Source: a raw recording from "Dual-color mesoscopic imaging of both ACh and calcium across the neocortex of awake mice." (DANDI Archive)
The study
The authors image acetylcholine (ACh) and calcium together across the dorsal neocortex of awake mice, head-fixed and free to run on a wheel, to ask how ACh release varies over space and time and how it relates to behavioural state and cortical activity.

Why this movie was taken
It is one excerpt of a collection of sessions with no stimulus, drifting gratings or air puffs; it was not chosen for what it shows. Adult C57BL/6J mouse grabAM08, virally injected as a newborn, is imaged through the intact skull. Left panel: ACh3.0 (extracellular ACh). Right panel: simultaneous jRCaMP1b (neuronal calcium). Each shows both hemispheres, anterior up, as haemodynamically corrected dF/F, brighter is higher (ACh -2.3 to +3.8%, calcium -2.1 to +6.0%); midline and surroundings are masked black. A 200 ms air puff to the fur of the back comes at 14.8-15.0 s. No locomotion was scored; wheel speed was 0 throughout. The clip is 0-59.7 s, 200 frames, 0.3 s each (three 10 Hz frames averaged), median filtered and smoothed. Single cells are not resolved; no motion or bleaching correction was added; the picture may be rotated or mirrored. No scale.

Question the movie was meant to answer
Do the ACh and calcium signals change over the minute, including around the puff, and if so where, when, and alike or differently in the two panels?

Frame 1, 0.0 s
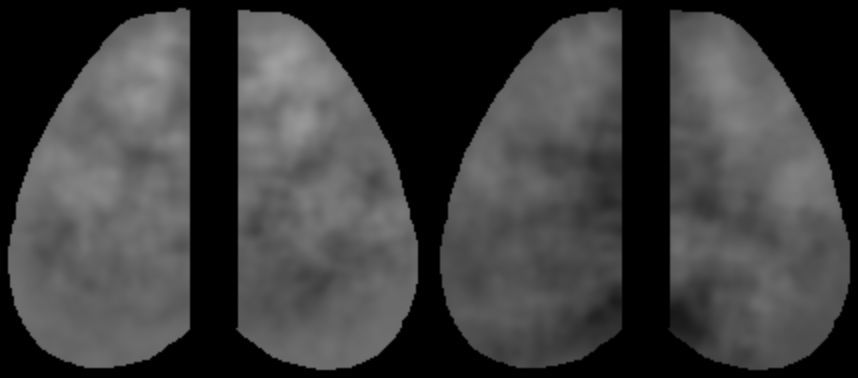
The system is the dorsal neocortex of an awake, stationary mouse, together with the cholinergic input that modulates it. From other work, basal forebrain neurons send axons throughout this sheet, and the ACh they release acts on muscarinic and nicotinic receptors to shift cortical excitability, typically with arousal, facial movement or running. ACh3.0 is a muscarinic-receptor-based sensor that brightens when extracellular ACh binds it. jRCaMP1b reports calcium entering active neurons, pooled here over many cell bodies and processes. The puff to the back, almost 15 s away, will test whether a brief, probably arousing touch recruits ACh release, cortical firing or both, and whether they share a map.

For now the cortex is in undisturbed quiet wakefulness, with both signals near the bottom half of their ranges. ACh is close to baseline and patchy, modestly higher in frontal, probably secondary motor, cortex of both hemispheres. Calcium is also slightly higher in frontal and lateral areas, but lowest along the midline and at the posteromedial edge, probably retrosplenial cortex, again on both sides. The rough bilateral symmetry suggests activity coordinated across hemispheres, whereas the fine mottling may be partly noise. One frame cannot show whether these patterns are stable or passing.

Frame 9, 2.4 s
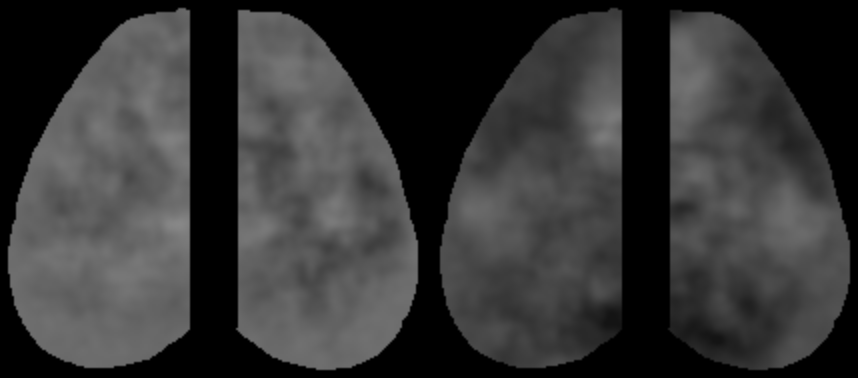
Cortical networks are active without any stimulus, in brief coordinated bouts. Calcium sinks across both hemispheres to a low at 0.6 s and recovers over lateral and other areas, then rises in two short pulses about 0.6 s apart. The first, at 1.5 s, is diffuse and fades at 1.8 s. At 2.1 s it rises most in medial frontal cortex, probably secondary motor, and in a lateral patch, probably somatosensory, in both hemispheres. By 2.4 s the lateral patches have largely faded, while medial frontal activity lingers above darker lateral frontal cortex. Callosal and long-range frontal-sensory connections could synchronise these mirrored sites; a small whisker or face movement, invisible to the wheel, could also drive them. The extreme posteromedial edge stays among the lowest regions throughout, though it too lifts a little with the second pulse.

ACh does not surge with these pulses. Its early frontal elevation fades, and its level in central and parietal cortex dips at 0.9-1.2 s, just after the calcium low, before returning towards baseline by 2.4 s. The pulses therefore probably reflect cortical or thalamocortical circuitry more than a detectable ACh surge.

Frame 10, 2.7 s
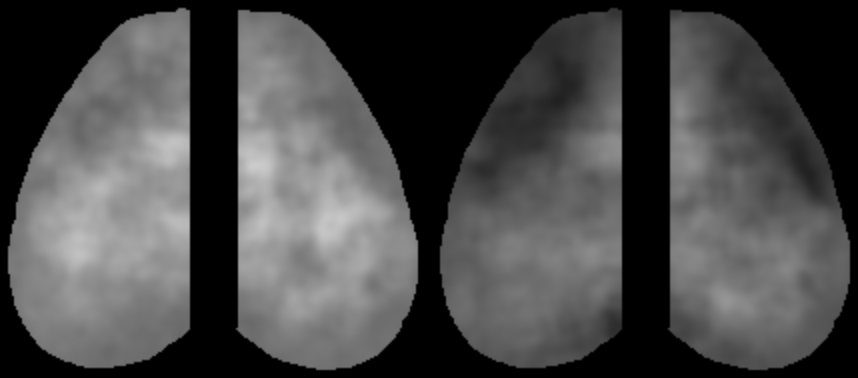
Extracellular ACh now rises across both hemispheres within one 0.3 s step, by about 1% dF/F on average, with no stimulus or running. The gain is largest in a central belt, probably somatosensory-parietal cortex, and in medial cortex beside the midline; far anterior, frontolateral and posterior cortex brighten less. This bilateral jump, well beyond the earlier mottling, suggests that cholinergic axons released ACh together, perhaps during a brief arousal or facial movement. Residual haemodynamic signal is an alternative, and one frame cannot show whether the rise lasts.

Calcium is redistributed rather than raised everywhere. Frontolateral cortex falls slightly further, medial frontal activity is no longer dominant, and central-to-posterior cortex becomes more active, including much of the formerly quiet posteromedial region, though its extreme edge stays low. The maps therefore overlap in central cortex but diverge frontally. ACh rises in the same step as this medial-to-posterior calcium, about 0.6 s after the frontal and lateral pulse, so which process recruits the other is unresolved.

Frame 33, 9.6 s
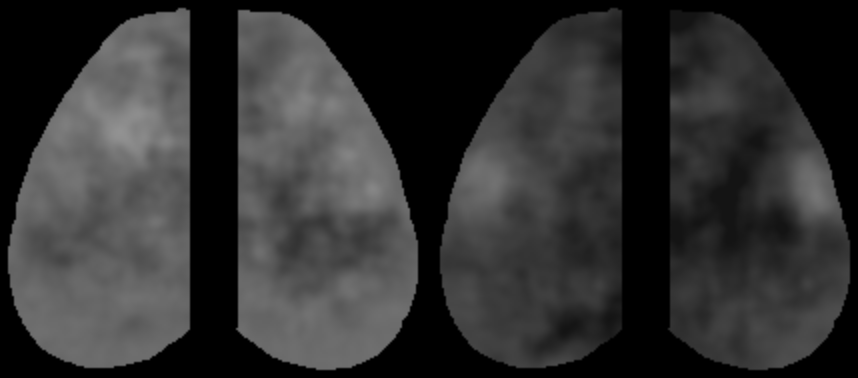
Cholinergic tone and cortical firing both keep fluctuating in this still, unstimulated mouse, meeting at one moment and separating the next. The ACh surge peaks at 3.3 s and is mostly gone by 3.9-4.5 s, as expected if acetylcholinesterase clears a short release. ACh jumps again at 6.9 s in much the same central, probably somatosensory-parietal, belt of both hemispheres, holds until about 8.4 s, then fades to near baseline by 9.6 s. This repeated map suggests that the same cholinergic projections were recruited twice, though shared residual blood signal could look similar; the sharp-edged low patches in one parietal area before the second rise are probably partly vascular.

Calcium falls widely to a low at 3.6 s while ACh is still raised. It then gathers in parietal and posterior cortex by 6.3-6.6 s, and peaks there and beside the midline at 6.9 s as ACh jumps, with frontolateral cortex again weaker. This repeats the combination at 2.7 s. One step later, at 7.2 s, calcium shifts to frontolateral cortex while the ACh map holds, so raised ACh does not impose one fixed firing pattern. By 9.6 s most cortex is quiet except paired lateral patches, probably whisker or face somatosensory cortex, perhaps reflecting facial movement or spontaneous callosal coupling.

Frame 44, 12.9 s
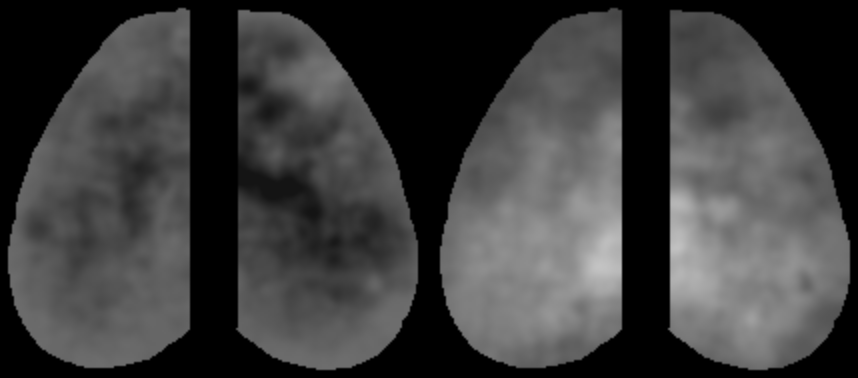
Cortical neurons produce two widespread calcium bouts about 2 s apart while ACh stays low, so large-scale activity here does not need a detectable ACh surge. The first, building along the midline at 10.5 s and peaking at 10.8 s, spans central and lateral, probably somatosensory, cortex and the midline of both hemispheres, more strongly in one. It has largely collapsed by 11.4 s, and calcium is still low at 12.3 s. By 12.9 s a second bout is strongest along the posterior midline, probably retrosplenial cortex, and spreads over posterior cortex, with frontal areas weaker. Even the posteromedial edge, so often the quietest region before, now takes part.

ACh meanwhile dips in the central belt that rose earlier, deepest in one hemisphere at 12.3-12.9 s. Low cholinergic tone favours slow, synchronous cortical fluctuations in other work, so this may be a lull in arousal. However, the sharp, elongated, one-sided lows look partly vascular. Both bouts precede the puff, so a later calcium rise must be judged against this spontaneous activity.

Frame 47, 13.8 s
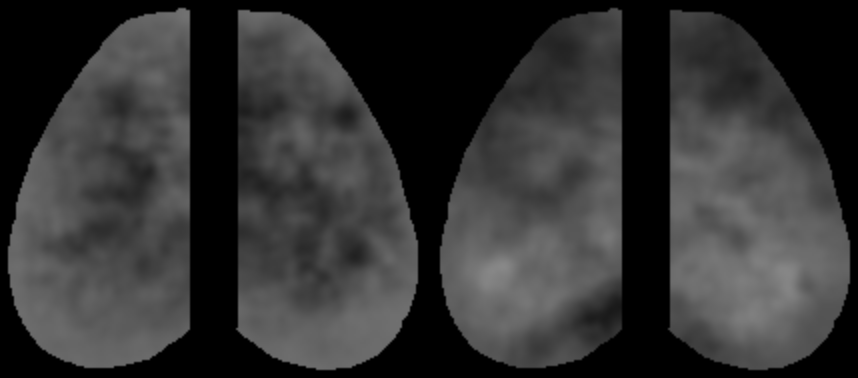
The second calcium bout breaks up area by area rather than switching off everywhere. Its midline peak, probably in retrosplenial cortex, fades sharply by 13.2 s. Posterolateral cortex, probably visual and posterior parietal, stays active in both hemispheres and brightens again at 13.5 s before weakening. Frontal cortex falls to a clear bilateral low by 13.8 s. Activity may have passed from midline to lateral networks through corticocortical links, or these areas may simply have stopped firing at different times; jRCaMP1b decays slowly, so firing probably ended before the signal did. The extreme posteromedial edge darkens progressively, far more in one hemisphere, which could be local quiet but also residual blood signal near large venous sinuses.

ACh stays low centrally, with no surge accompanying this reorganisation. The sharp one-sided low softens into patchier, more bilateral lows, making a fall in cholinergic tone somewhat more plausible, though vascular contamination remains possible. About 1 s before the puff, ACh is therefore low while calcium is still declining.

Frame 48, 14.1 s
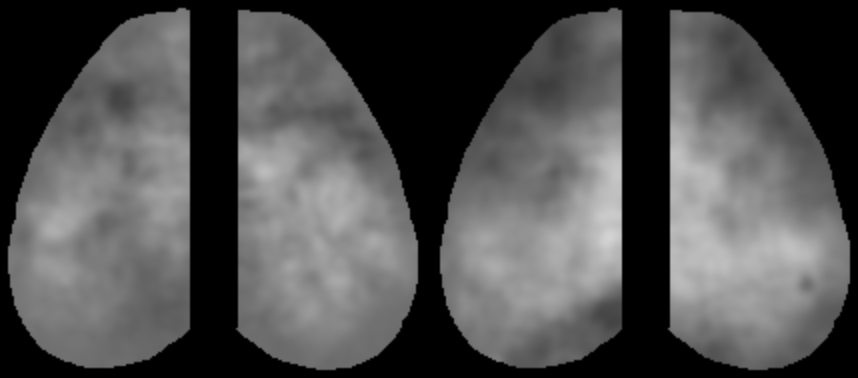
Cholinergic axons probably release ACh again, this time together with a new calcium bout and still before the puff, so neither rise can be a response to it. Within 0.3 s, ACh climbs from its central low to above its surroundings in somatosensory-parietal cortex of both hemispheres, more broadly in one and most clearly in a lateral patch in the other. Frontal and far posterior cortex change less.

Calcium rises most along the midline, probably in medial motor and retrosplenial cortex, and spreads into posterior parietal and visual areas. Frontolateral cortex stays relatively low on both sides, and the extreme posteromedial edge does so in one hemisphere only. The decline seen at 13.8 s was therefore a pause, not a settling into quiet.

This pairing resembles 2.7 and 6.9 s: central ACh with medial-to-posterior calcium and weaker frontolateral cortex. A brief arousal or facial movement could drive both signals, but the simultaneous rise does not show which came first, and shared residual artefact remains possible. The puff is still 0.7 s away, so its effect must be judged against a cortex that is already fluctuating.

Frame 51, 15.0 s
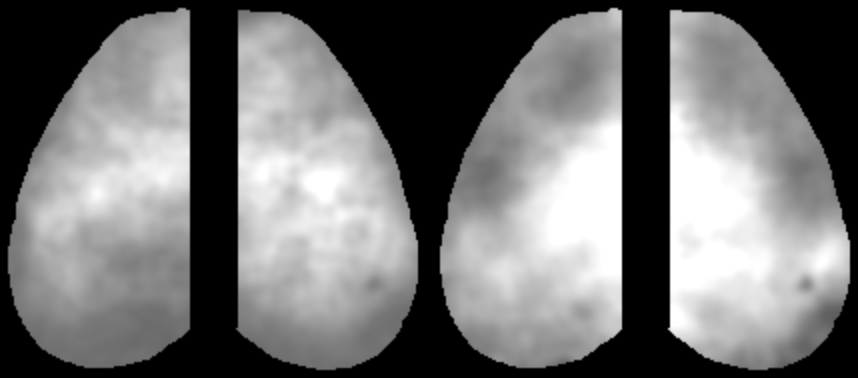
Cortical neurons respond to the air puff with a large, bilateral burst of activity. Calcium first falls through 14.4 s to a widespread low at 14.7 s, ending the spontaneous bout of 14.1 s before the puff takes effect. By 15.0 s it rises almost everywhere, by about 4% dF/F in one 0.3 s step, and reaches the top of the display range from medial motor through probable trunk and hindlimb somatosensory cortex to parietal-retrosplenial cortex. This is more than twice the size of the earlier bouts, and its timing and body-related location favour an evoked response, probably thalamocortical touch input spreading through cortical links. Frontolateral and probable face areas rise less. A posterolateral patch, stronger in one hemisphere, could be auditory cortex responding to the puff's sound.

ACh had risen spontaneously, levelled off and begun to ease at 14.7 s. It then makes a second, larger jump of about 1.2% dF/F in the same step as calcium, across the somatosensory-parietal belt and medial frontal cortex, while far posterior cortex barely changes. Cholinergic axons were probably recruited by arousal: the recorded pupil area is about three-quarters of its session median in the 3 s before and nearly three times it in the 3 s after. A startle movement could contribute to both signals.

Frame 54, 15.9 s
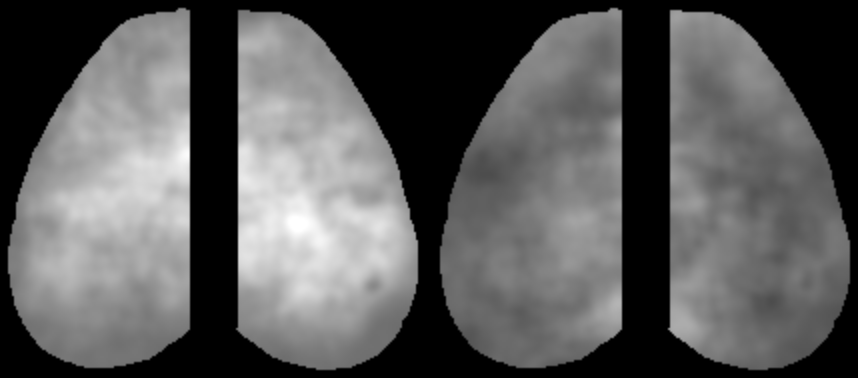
The cortex's two responses now separate: the calcium burst decays through this interval, while extracellular ACh stays raised. Calcium first shrinks to a medial core at 15.3 s, probably trunk and hindlimb somatosensory cortex with adjoining midline areas, and still averages about two-thirds of its peak at 15.6 s. The posterolateral patch stands out at 15.3 s but not at 15.6 s. By 15.9 s the mean has fallen to about a third of its peak, modestly above baseline, as expected if touch input stopped and local inhibition and adaptation curtailed firing. Lasting at least 0.9 s near its height, the burst outlives the 0.3-0.6 s spontaneous bouts before it; the indicator's half-decay of roughly 0.5 s in mouse cortex (PMC4846379) means firing probably ended sooner than the signal. Only the extreme posteromedial edge stays clearly high, probably retrosplenial cortex, though it lies near large venous sinuses.

ACh peaks at 15.3 s in the central belt and medial frontal cortex, then extends into parietal cortex as frontal levels subside. By 15.9 s it is only slightly weaker, with its peak in one hemisphere's parietal cortex. Continued cholinergic firing, probably from lingering arousal, could sustain it, but slow ACh clearance or sensor unbinding could too.

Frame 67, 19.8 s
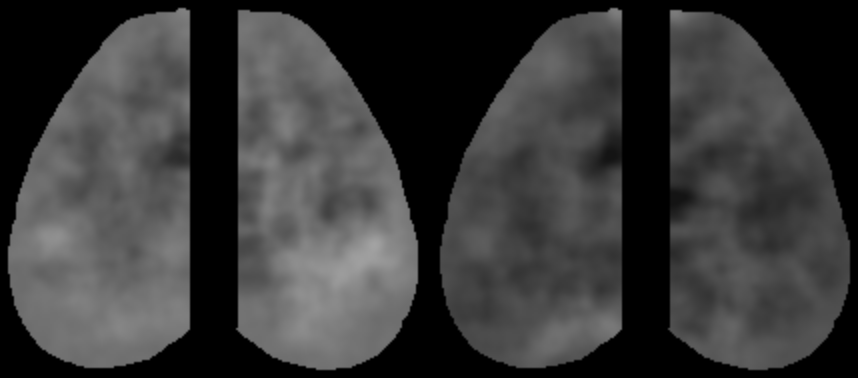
The puff's cholinergic response winds down over seconds, while cortical firing falls, partly recovers and falls again. ACh weakens from 15.9 to 18.0 s, lasting longer in parietal cortex of one hemisphere. A modest, more bilateral rise at 18.6 s is followed by a sharp central and frontal drop by 19.8 s, leaving posterior and posterolateral cortex relatively higher. Acetylcholinesterase clearing ACh as release wanes would explain the slow decline, with the small rise perhaps renewed release.

Calcium reaches a broad low at 17.1 s, possibly inhibition and adaptation after the burst, then recovers by 18.6 s, including lateral frontal cortex, before sinking again by 19.8 s. This resembles the earlier spontaneous fluctuations more than a second puff response. The posteromedial edge stays high until 19.2 s, then weakens.

At 19.8 s, matching dark spots beside the midline and in one parietal area appear in both signals, so residual blood absorption probably exaggerates the final shared drop.

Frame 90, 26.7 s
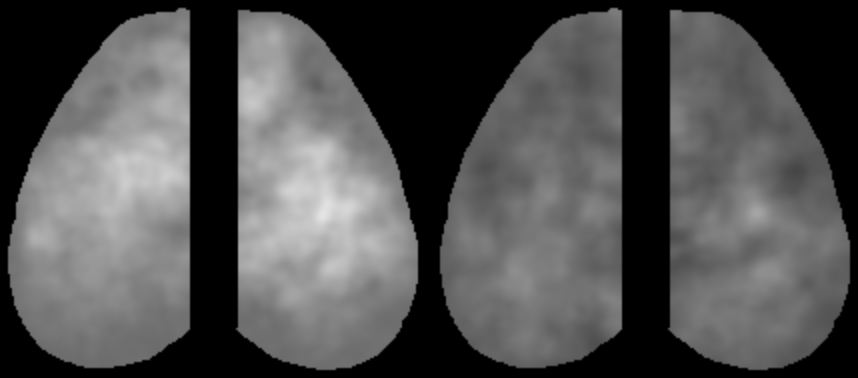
Cholinergic axons probably release ACh in two further spontaneous surges, up to 12 s after the puff and with the mouse still stationary, so neither is likely to be a direct puff response. From its low at 20.4 s ACh climbs to a first, moderate surge at 21.3-22.8 s in central and parietal cortex of both hemispheres, then falls back to a central low at 24.3 s. It steps up again at 25.2 s, dips at 26.1 s, and by 26.7 s fills the somatosensory-parietal belt and medial frontal cortex, most strongly in one hemisphere. Frontolateral and far posterior cortex lag, suggesting that the same projections were recruited each time. Arousal is a likely driver, since the recorded pupil stays at about twice its session median.

Calcium relates differently to each step. During the first surge it barely changes overall, with frontal cortex more active than posterior at 22.2 s. The 25.2 s step comes with a medial-to-posterior calcium bout and weaker frontolateral cortex, the pairing seen at 2.7 and 14.1 s. By 25.5 s activity shifts frontolaterally around paired lateral lows, probably in face somatosensory cortex. At 26.7 s it is moderate and fairly even. ACh release therefore accompanies anything from almost no calcium change to a clear bout.

The shared midline spot persists to 22.2 s, supporting residual blood signal there; the later ACh surge lacks a matching calcium map.

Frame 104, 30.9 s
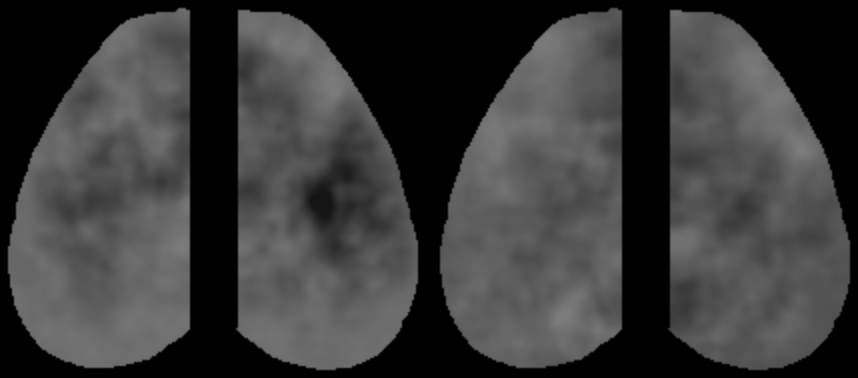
Cholinergic tone and cortical firing wane together, but firing falls further and recovers sooner. ACh peaks at 27.0 s, strongest in parietal cortex of one hemisphere, and calcium is moderately raised at the same moment. Both then decline over almost 2 s: ACh settles just above its baseline by 28.8 s, as expected if release wanes and acetylcholinesterase clears the transmitter, while calcium sinks to a bilateral low at 28.8-29.1 s, deepest beside the midline and in parietal cortex of one side. Shared loss of arousal drive would explain the common decline; ACh-recruited inhibition could deepen the calcium low, but the order does not show it.

At 29.4 s ACh rises again, mainly in frontal cortex of both hemispheres, as calcium returns there first, frontolaterally. This is a different map from the central surges and could reflect cholinergic axons serving motor areas, perhaps with a facial movement. Calcium is near baseline nearly everywhere by 30.9 s.

ACh meanwhile drops below its surroundings in the somatosensory-parietal belt of both hemispheres, the region that surged, while posterior cortex barely changes. Release has probably lapsed where it fluctuates most; the compact, very low one-sided core, only weakly matched in calcium, may be partly vascular.

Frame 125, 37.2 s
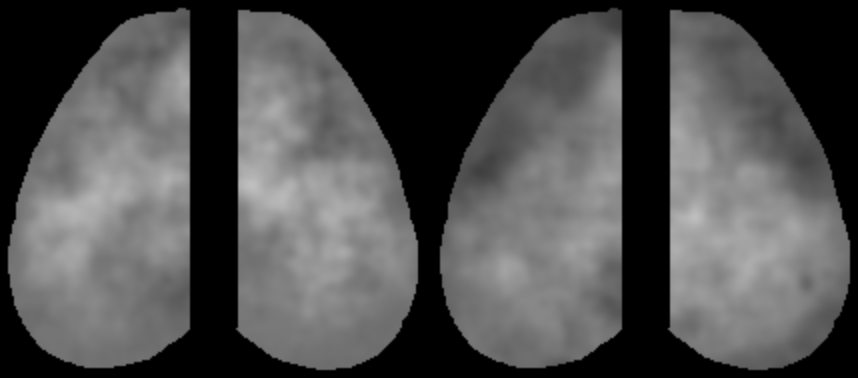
Cholinergic tone swings from one of its two deepest lapses so far to a surge in little over a second, and cortical firing joins it only modestly. By 31.8 s ACh has collapsed through the somatosensory-parietal belt and medial frontal cortex of both hemispheres, sparing far posterior cortex. In the central belt this is no deeper than at 12.6 s, but it is more symmetrical and reaches medial frontal cortex on both sides, making a real lapse in release likelier than a purely vascular low, although residual blood signal may sharpen its darkest spots. ACh is high by 32.7-33.0 s in much the same territory, then mostly subsides by 33.9 s; cholinergic axons probably fired together briefly after a pause.

Calcium rises with that surge by under 1% dF/F at 32.7 s, diffusely and with no frontolateral low, then sinks by 33.3-33.6 s while ACh is still above its earlier low. A small rebound fades by 35.1 s. At 37.2 s both signals rise in the same step: ACh centrally and medially, calcium from medial frontal to posterior cortex, with frontolateral cortex low. This repeats the pairing at 2.7, 14.1 and 25.2 s, suggesting a recurring state, perhaps brief arousal or facial movement, that recruits both systems, with a calcium share that varies from one event to the next.

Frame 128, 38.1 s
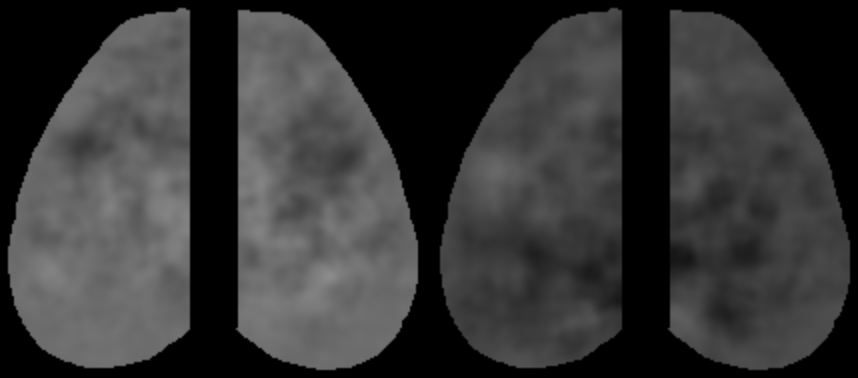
Cortical firing shuts down within about a second, and extracellular ACh falls slightly later. Calcium has already dropped widely by 37.5 s, further in one hemisphere, with the deepest low at its posteromedial, probably retrosplenial, edge. The low then spreads through medial and parietal cortex on both sides by 37.8 s, leaving a faint lateral patch, probably somatosensory, relatively active. By 38.1 s nearly all of the cortex is quiet. Neurons have probably entered a shared low-firing phase as excitatory drive waned or inhibition caught up. Compact dark spots beside the midline may be partly vascular.

ACh is still high centrally and medially at 37.5 s, most clearly in one hemisphere, and subsides only as calcium approaches its low. By 38.1 s paired lows appear in anterior somatosensory or adjoining motor cortex, while posterior cortex barely changes. This order resembles the aftermath of the puff: raised ACh does not keep the calcium bout going. Slow sensor unbinding could contribute to the lag.

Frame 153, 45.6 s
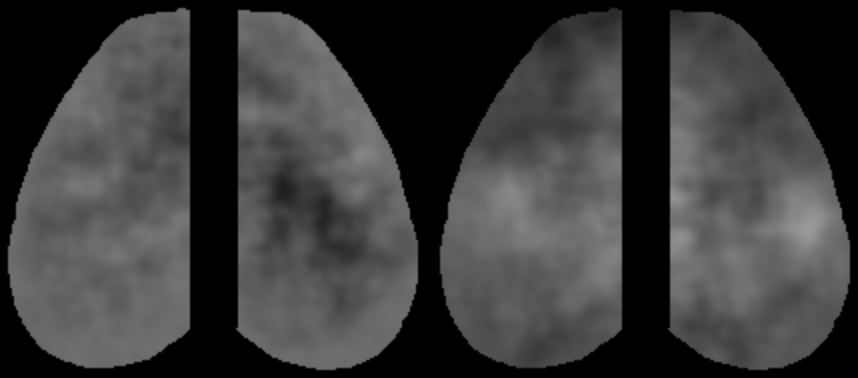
Cortical firing moves from lateral and frontal patterns to a bilateral bout, and a strong cholinergic surge then follows as firing collapses. Out of the quiet at 38.1 s, a lateral calcium patch, probably whisker or face somatosensory cortex, appears in one hemisphere by 39.3 s and persists to 40.5 s; frontolateral cortex activates on both sides from 39.6 s. One-sided whisker input or movement would fit, and shows that these lateral sites need not fire as a mirrored pair.

Both signals fall centrally by 42.0 s. The lateral patch returns at 42.3 s, and by 42.9 s calcium spans both lateral patches, the midline and posterior cortex; at 43.2 s it shrinks to medial frontal cortex and the lateral pair, repeating the 2.1 s map. At 43.5 s ACh jumps through the somatosensory-parietal belt and medial frontal cortex of both hemispheres while calcium drops almost everywhere, and calcium is lower still at 43.8 s. This is the clearest release without firing so far, and fits other work in which activating cholinergic axons alone did not drive local neurons (PMC11281783). ACh subsides by 44.1 s.

ACh then sinks again, mainly in one hemisphere's central-parietal cortex, while by 45.6 s calcium recovers in midline, parietal and lateral cortex. Firing therefore also proceeds with low ACh, though this one-sided low may be partly vascular.

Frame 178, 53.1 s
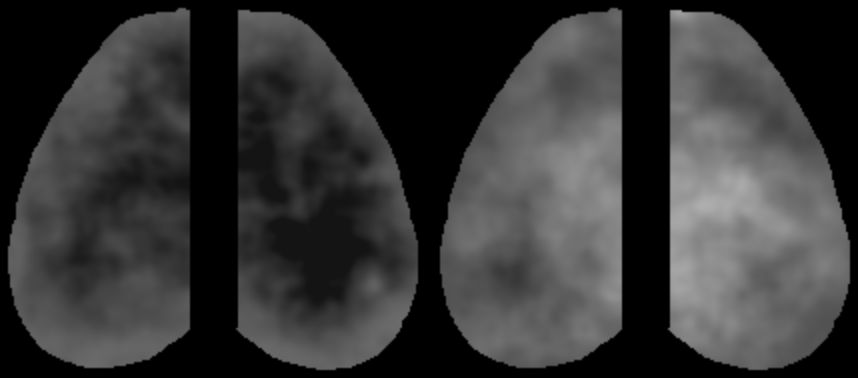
Cortical neurons fire a series of spontaneous bouts, ending in a very large one, while cholinergic tone sinks to its lowest yet. Calcium peaks repeatedly from 45.9 s: first in paired lateral patches with the midline, then at 46.5 and 47.1 s along the posterior midline, probably retrosplenial cortex, and at 48.0 and 48.9 s across posterior and lateral cortex. It shrinks to medial frontal cortex and lateral patches at 49.2 s (the map of 2.1 and 43.2 s), then gathers frontolaterally by 49.8-51.0 s. At 51.9 s it floods parietal, retrosplenial and probable visual cortex on both sides, more strongly in one, and has mostly fallen 0.3 s later; activity is moderate by 53.1 s. Its mean is about two-thirds of the puff burst and it is far briefer, but size alone no longer marks a bout as evoked; timing, location and duration must.

ACh drops through the central belt at 48.0 s, partly recovers, then falls again, reaching the display floor across about 15% of one hemisphere, in parietal and medial cortex, at 52.8-53.1 s. Recurrent synchronous bouts under low ACh fit waning arousal, perhaps drowsiness, and the recorded pupil has narrowed to about half its session median, its smallest in the clip so far. The parietal low precedes the large bout, but its later deepening could partly be blood flow following that activity.

